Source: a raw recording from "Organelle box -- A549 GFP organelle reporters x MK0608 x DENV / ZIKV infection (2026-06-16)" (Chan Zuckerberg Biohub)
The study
Live A549 human lung adenocarcinoma cells carrying one GFP organelle marker and one mCherry virus reporter are imaged with or without dengue or Zika virus, and with MK-0608 (an inhibitor of viral genome replication) or its solvent DMSO.

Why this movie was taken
It is one of nine fields from well B6, the uninfected, drug-treated control (MK-0608, 30 µM); companion wells are uninfected with DMSO, or Zika-infected with DMSO or drug. Top left: GFP-G3BP1, a stress granule marker. Top right: label-free phase, one plane. Bottom left: mCherry pAL17, a Zika translocation sensor; from general knowledge, such sensors are anchored in the endoplasmic reticulum and move into the nucleus once cut by the viral protease. Bottom right: merge, GFP green, mCherry magenta. Spinning-disk confocal, 0.353 µm per pixel; four frames at 0, 6, 12 and 18 h after the first frame. The time of drug addition is not given. GFP is a maximum projection that may not span the whole cell depth. Fluorescence is shown at gamma 0.7 with fixed contrast; bright parts can saturate. Bleaching, drift and focus are uncorrected. Cells can move, divide or detach unseen between frames. The recording was not chosen for what it shows and may be uneventful.

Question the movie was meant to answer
Without virus but with MK-0608, do the distribution and brightness of G3BP1 and the sensor, and the cells' number and shape, change or stay the same over 18 h?

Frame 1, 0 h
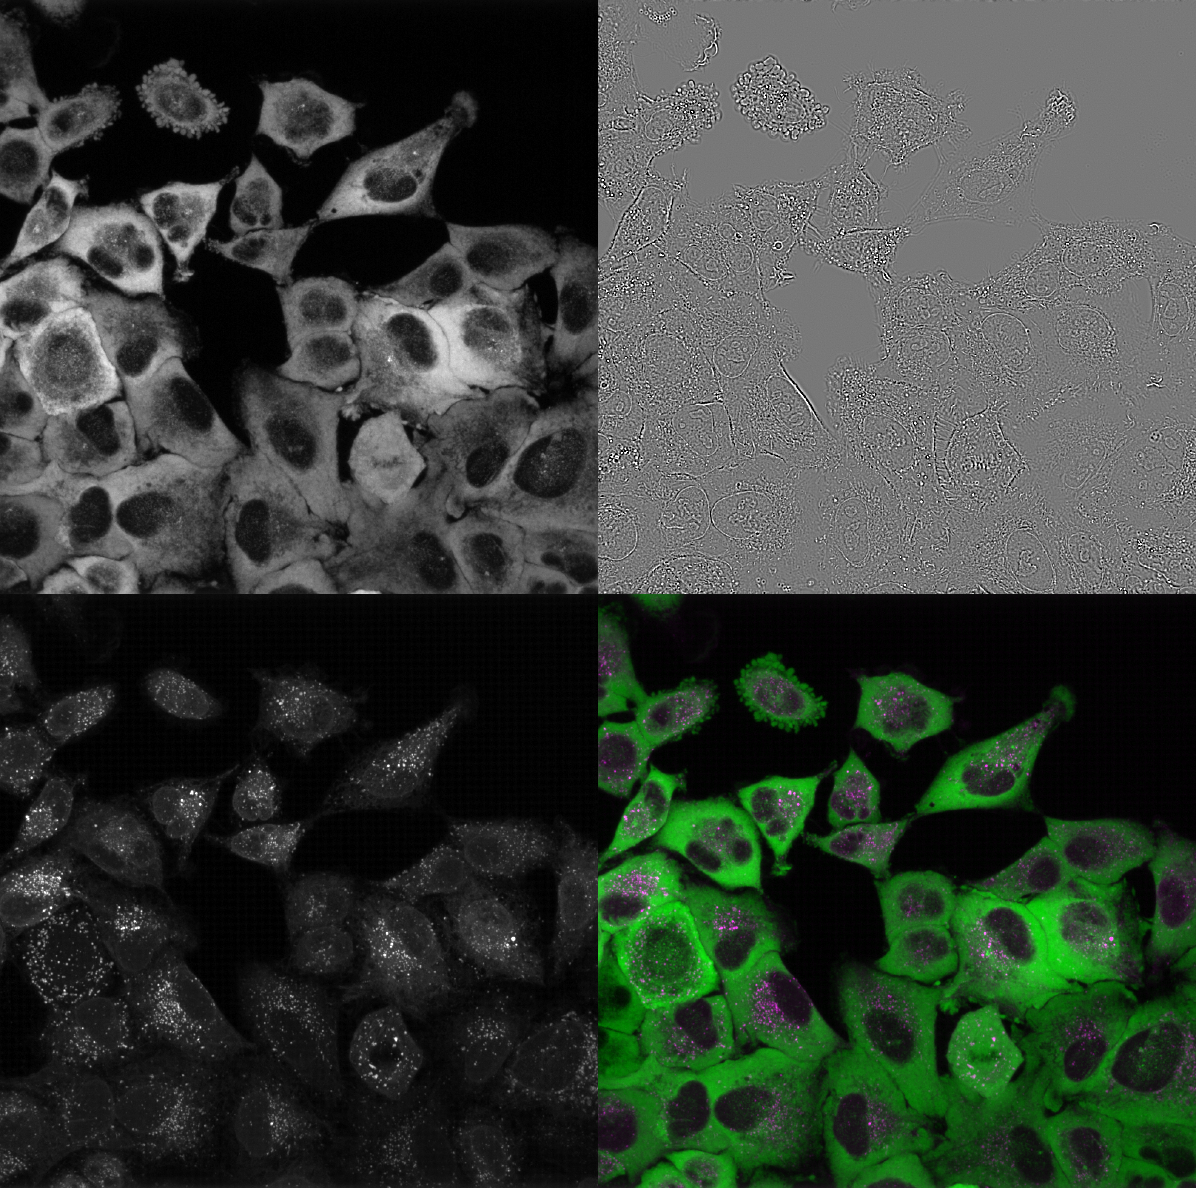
These A549 cells form a partly confluent epithelial sheet with open edges, and the experiment asks whether MK-0608 alone disturbs them. G3BP1 is an RNA-binding protein that is normally dispersed in the cytoplasm. When stress blocks translation initiation, it condenses with stalled mRNAs into stress granules. The sensor should leave its membrane anchor for the nucleus only if the Zika protease cuts it. MK-0608 is a nucleoside analogue that targets the viral polymerase, so uninfected cells should show only off-target effects on host RNA synthesis, stress or growth.

At present the cells look largely unstressed: G3BP1 fills the cytoplasm smoothly and is kept out of most nuclei, with only a few small puncta that don't amount to clear stress granules. Its level varies between cells, probably through uneven expression. The sensor gathers in bright, often perinuclear puncta that lie mostly outside nuclei; these may be lysosomes or aggregates rather than plain ER. Its dim haze is about as bright over nuclei as around them, so only a clear nuclear excess would count as release.

One compact cell near the sheet's lower middle has no nuclear boundary in G3BP1, and its central band excludes the sensor, probably a metaphase plate, so division seems to continue. At the free edge, one cell blebs all round and its neighbour along part of its rim, with G3BP1 entering the blebs but almost no sensor. DMSO-treated sheets have similarly fringed edge cells, so this is more likely reversible cortical blebbing than drug damage, though early death is possible.

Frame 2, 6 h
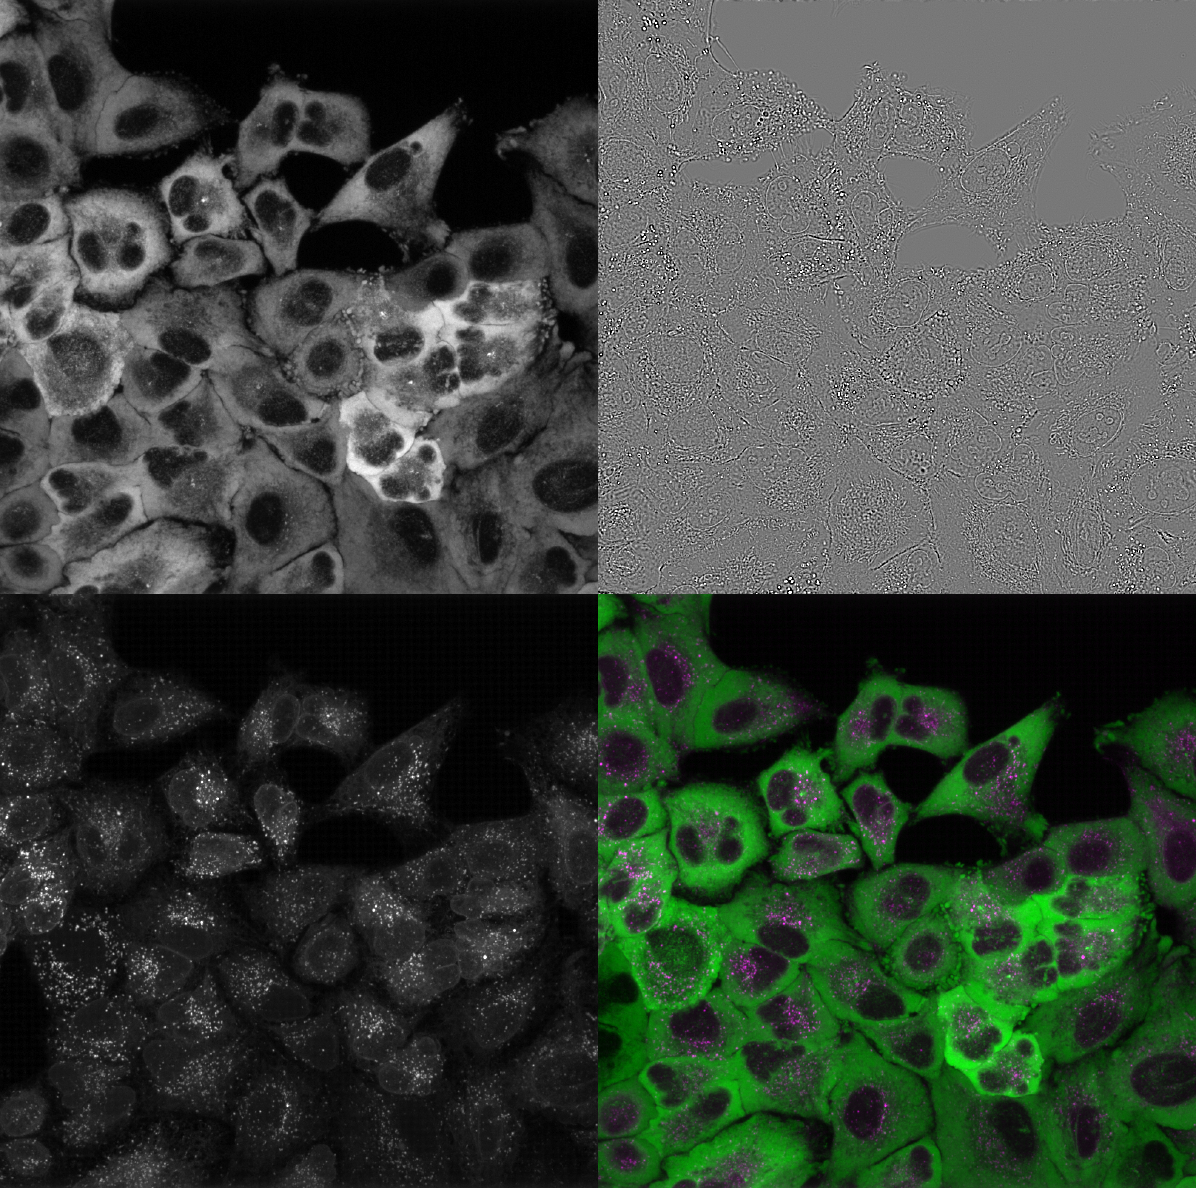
The sheet is still growing and closing its gaps, so 6 h with MK-0608 has not stopped division or spreading. Where the metaphase-like cell stood there are now two adjoining G3BP1-bright cells, very probably its daughters, which supports the earlier reading. The two bright neighbours above it have become a cluster of about four smaller cells, so both probably divided unseen. A lone cell at the upper free edge has also been replaced by two cells pressed along a seam, one with a divided nucleus, probably another sister pair. Several of these cells have lobed nuclei or extra small G3BP1-free bodies, perhaps micronuclei from faulty chromosome segregation. Lobed nuclei were already present at 0 h and also occur in DMSO-treated cells, so they cannot be pinned on the drug.

Cells have spread across the central gap. The blebbing cell is no longer recognisable; a flattened cell near its place could be it or its partly blebbing neighbour, so recovery is possible but unproven.

G3BP1 remains diffuse, with one or two foci in some cells, not a widespread stress-granule response. The sensor's puncta stay outside nuclei, and faint rims around some suggest a nuclear-envelope/ER pool beside the puncta.

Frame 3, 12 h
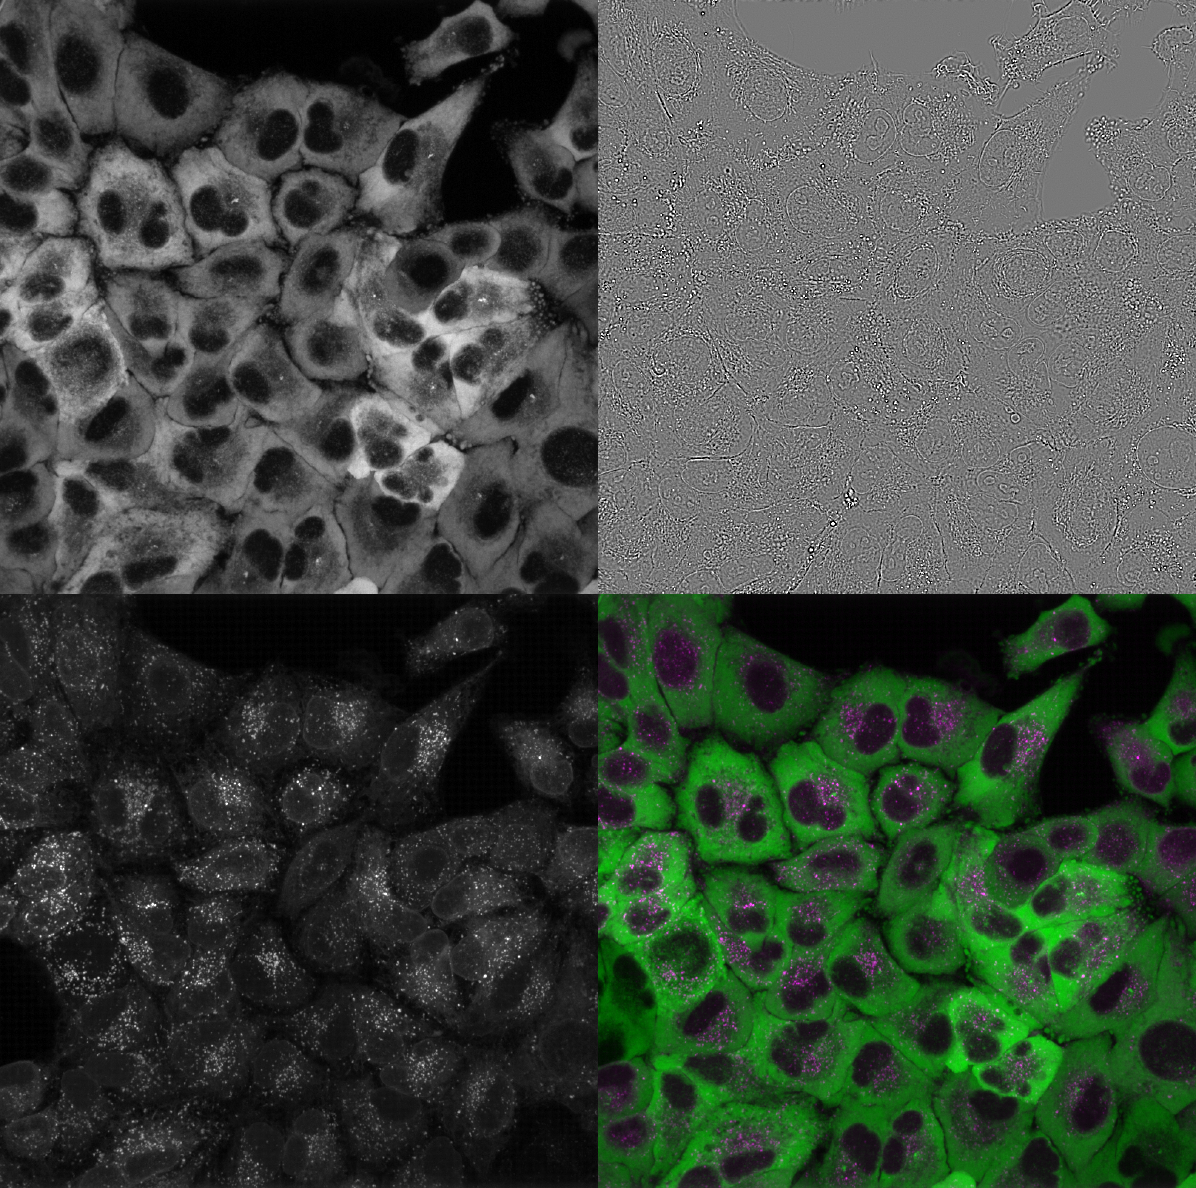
The sheet has sealed most of its internal gaps, so spreading and junction-like contact continue after 12 h of observation. Cells have closed over both central holes and the upper-left cleft, and the probable sisters at the upper margin have flattened into broad cells. Another cell now occupies the free space beyond the edge, probably having crept in from outside the view. The left-centre holds more, smaller cells, probably from at least one unseen division.

The bright probable daughters still have lobed nuclei and extra bodies, and a large cell at the upper left keeps several nuclear profiles. Six hours of persistence argues against nuclei caught just re-forming after mitosis. It fits stable segregation defects or failed cytokinesis; in HeLa cells under mild replication stress, micronuclei can last up to a whole cell cycle (PMC2851613). DMSO-treated cells carry similar nuclei, so the drug is not needed to explain them, though a smaller contribution remains untested.

G3BP1 stays diffuse, with one or a few irregular foci in some cells, unlike the many granules expected under acute translational arrest. The sensor's puncta remain outside nuclei, clustering beside the nucleus in several cells, and its haze is no stronger over nuclei than before, so there is no sign of cleavage.

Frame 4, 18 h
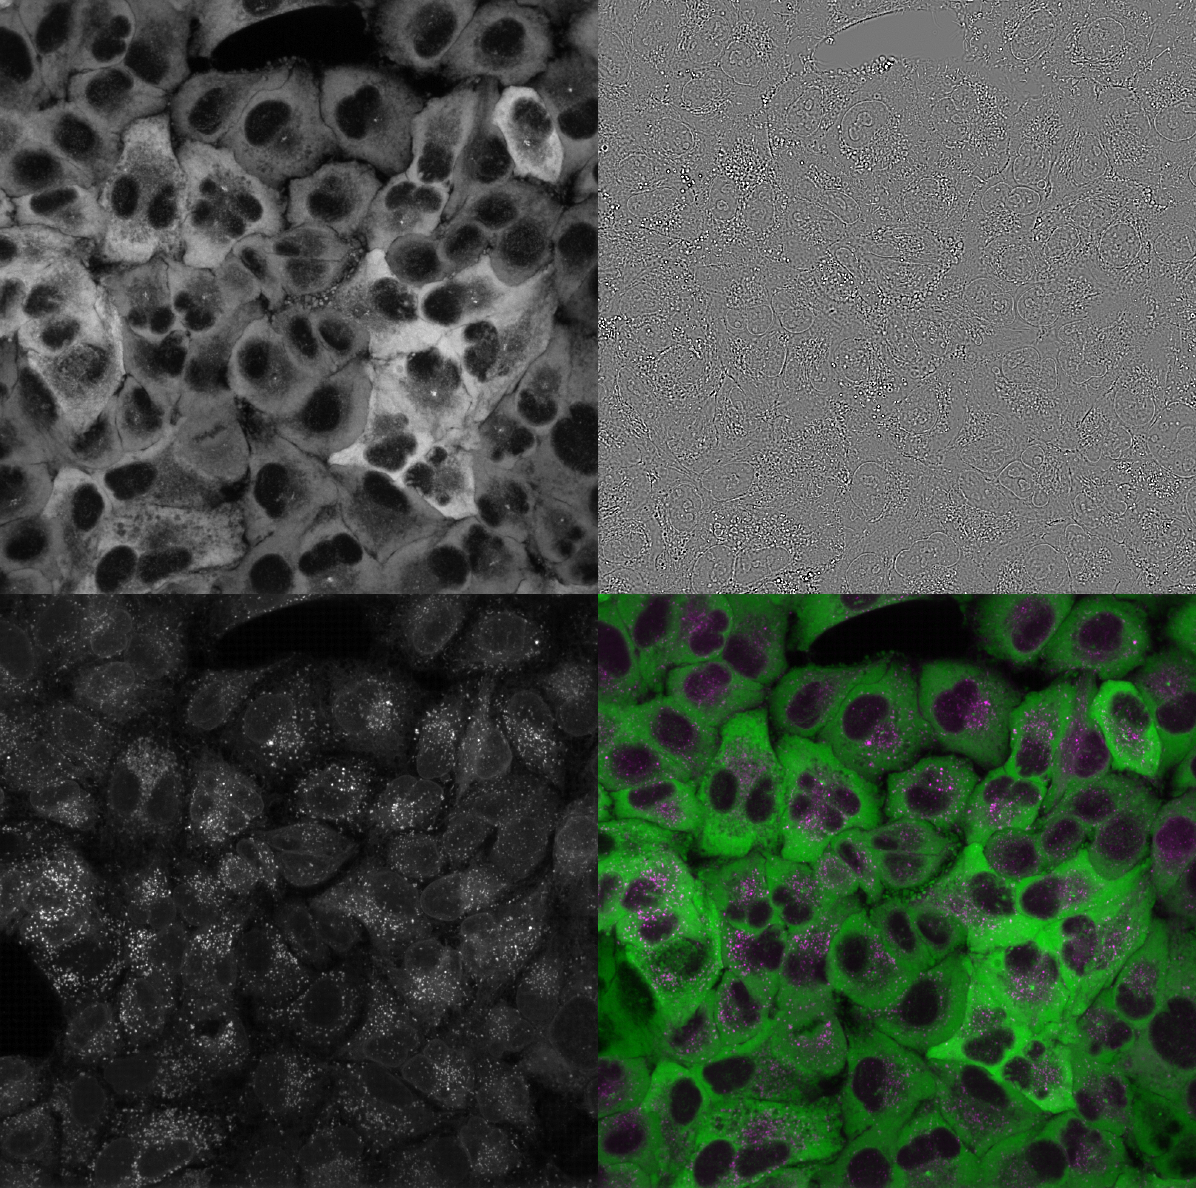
The sheet is still dividing at 18 h and has almost filled its free space; the main remaining opening is a narrow gap at the upper margin. A cell in the lower centre has lost its nuclear boundary in G3BP1, and a short band there excludes the sensor, so it is very probably at metaphase. Nearer the sheet's middle, two flattened nuclei face each other across a fresh, straight border, probably sisters just out of division. The long edge cell with a trailing process has given way to two adjoining cells of similar G3BP1 level, perhaps its daughters. MK-0608 therefore has not stopped the cell cycle, and DMSO-treated fields fill their space over a similar time, though a modest slowing would escape this comparison.

The bright daughters have flattened but keep their lobed nuclei. In the upper left, a cell that had a two-lobed nucleus now shows about four nuclear profiles, perhaps after an unseen mitosis without cytokinesis, or through further lobing. Its neighbour still has two.

G3BP1 stays diffuse with sparse foci, and the sensor stays in extranuclear puncta and faint nuclear rims, with no nuclear build-up of its haze. Neither reporter shows a widespread stress-granule response or sensor release over the 18 h.

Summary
These A549 cells behave as a growing epithelial sheet that divides, spreads and closes its gaps. G3BP1 is ready to condense into stress granules if translation initiation is blocked, and the sensor waits for a viral protease that is absent here. At 0 h the sheet has open edges and internal gaps, with one probable metaphase cell and blebbing at the margin. By 6 h two adjoining cells, very probably daughters, occupy the metaphase cell's place, another probable sister pair sits at the upper edge, and neighbours have spread across the central gap. By 12 h the central holes have closed. By 18 h the main opening left is a narrow one at the upper margin, and another probable metaphase cell and a pair of likely sisters show that division continues. Throughout, G3BP1 stays mostly diffuse in the cytoplasm with sparse foci. The sensor's puncta stay outside nuclei, often beside them, with faint nuclear rims and a dim haze that does not build up in nuclei. Several cells carry lobed or multiple nuclei from the start.

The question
Both reporters keep their distribution in all four frames. G3BP1 foci stay equally sparse, whereas in a Zika-infected DMSO field they rise more than twofold by 12 to 18 h. The sensor haze over nuclei stays at 0.8 to 0.9 of that around them, as in uninfected DMSO cells; in the infected field the ratio reaches about 1.4. Cells in view increase from roughly 40 to about 75, through division and probably some migration into the field, and cover about 89% of it instead of 63%. They change from spread, edge-bearing or elongated cells to packed, polygonal ones, as expected of a filling sheet. Typical G3BP1 brightness is steady over the covered area, with only the brightest cells slightly dimmer. Mean sensor brightness rises by about a fifth, mostly in the first 12 h, but it rises as much or slightly more in DMSO fields, so a drug cause is not needed; crowding or accumulating reporter could explain it. Two DMSO fields from one well fill at a similar or slightly faster pace. That argues against strong growth inhibition but cannot exclude a mild one, and brief responses between frames would be missed.

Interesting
1. Lobed or multiple nuclei are easy to find by 18 h, including the cell with about four profiles. This could reflect faulty segregation or failed cytokinesis. The shapes are clear, but DMSO fields contain similar ones, and a rise in their share, beyond simply more cells, is not established. Test with a DNA dye, frequent imaging and blinded counts against DMSO.

2. At the left edge, a G3BP1-positive area almost lacks sensor from 0 to 18 h. It probably contains cells that lost or silenced the sensor, which could not report infection. A DMSO field has sensor-poor areas too, so this looks like a property of the cell line rather than a drug effect. I am confident of the mismatch, not its cause. Test by sorting sensor-negative cells and measuring transgene copies and mRNA.

3. A large left-centre cell, ringed by coarse sensor puncta in every frame, shows no recognisable division. G3BP1 signal over its nucleus is strong at 0 and 6 h but weaker at 12 and 18 h. Fading without division suits cytoplasm projected over the nucleus in a tall cell that flattens, more than a fixed nuclear pool; it may still be polyploid or arrested. The pattern is clear; its meaning is a guess. Test with z-stacks, DNA content and proliferation markers.

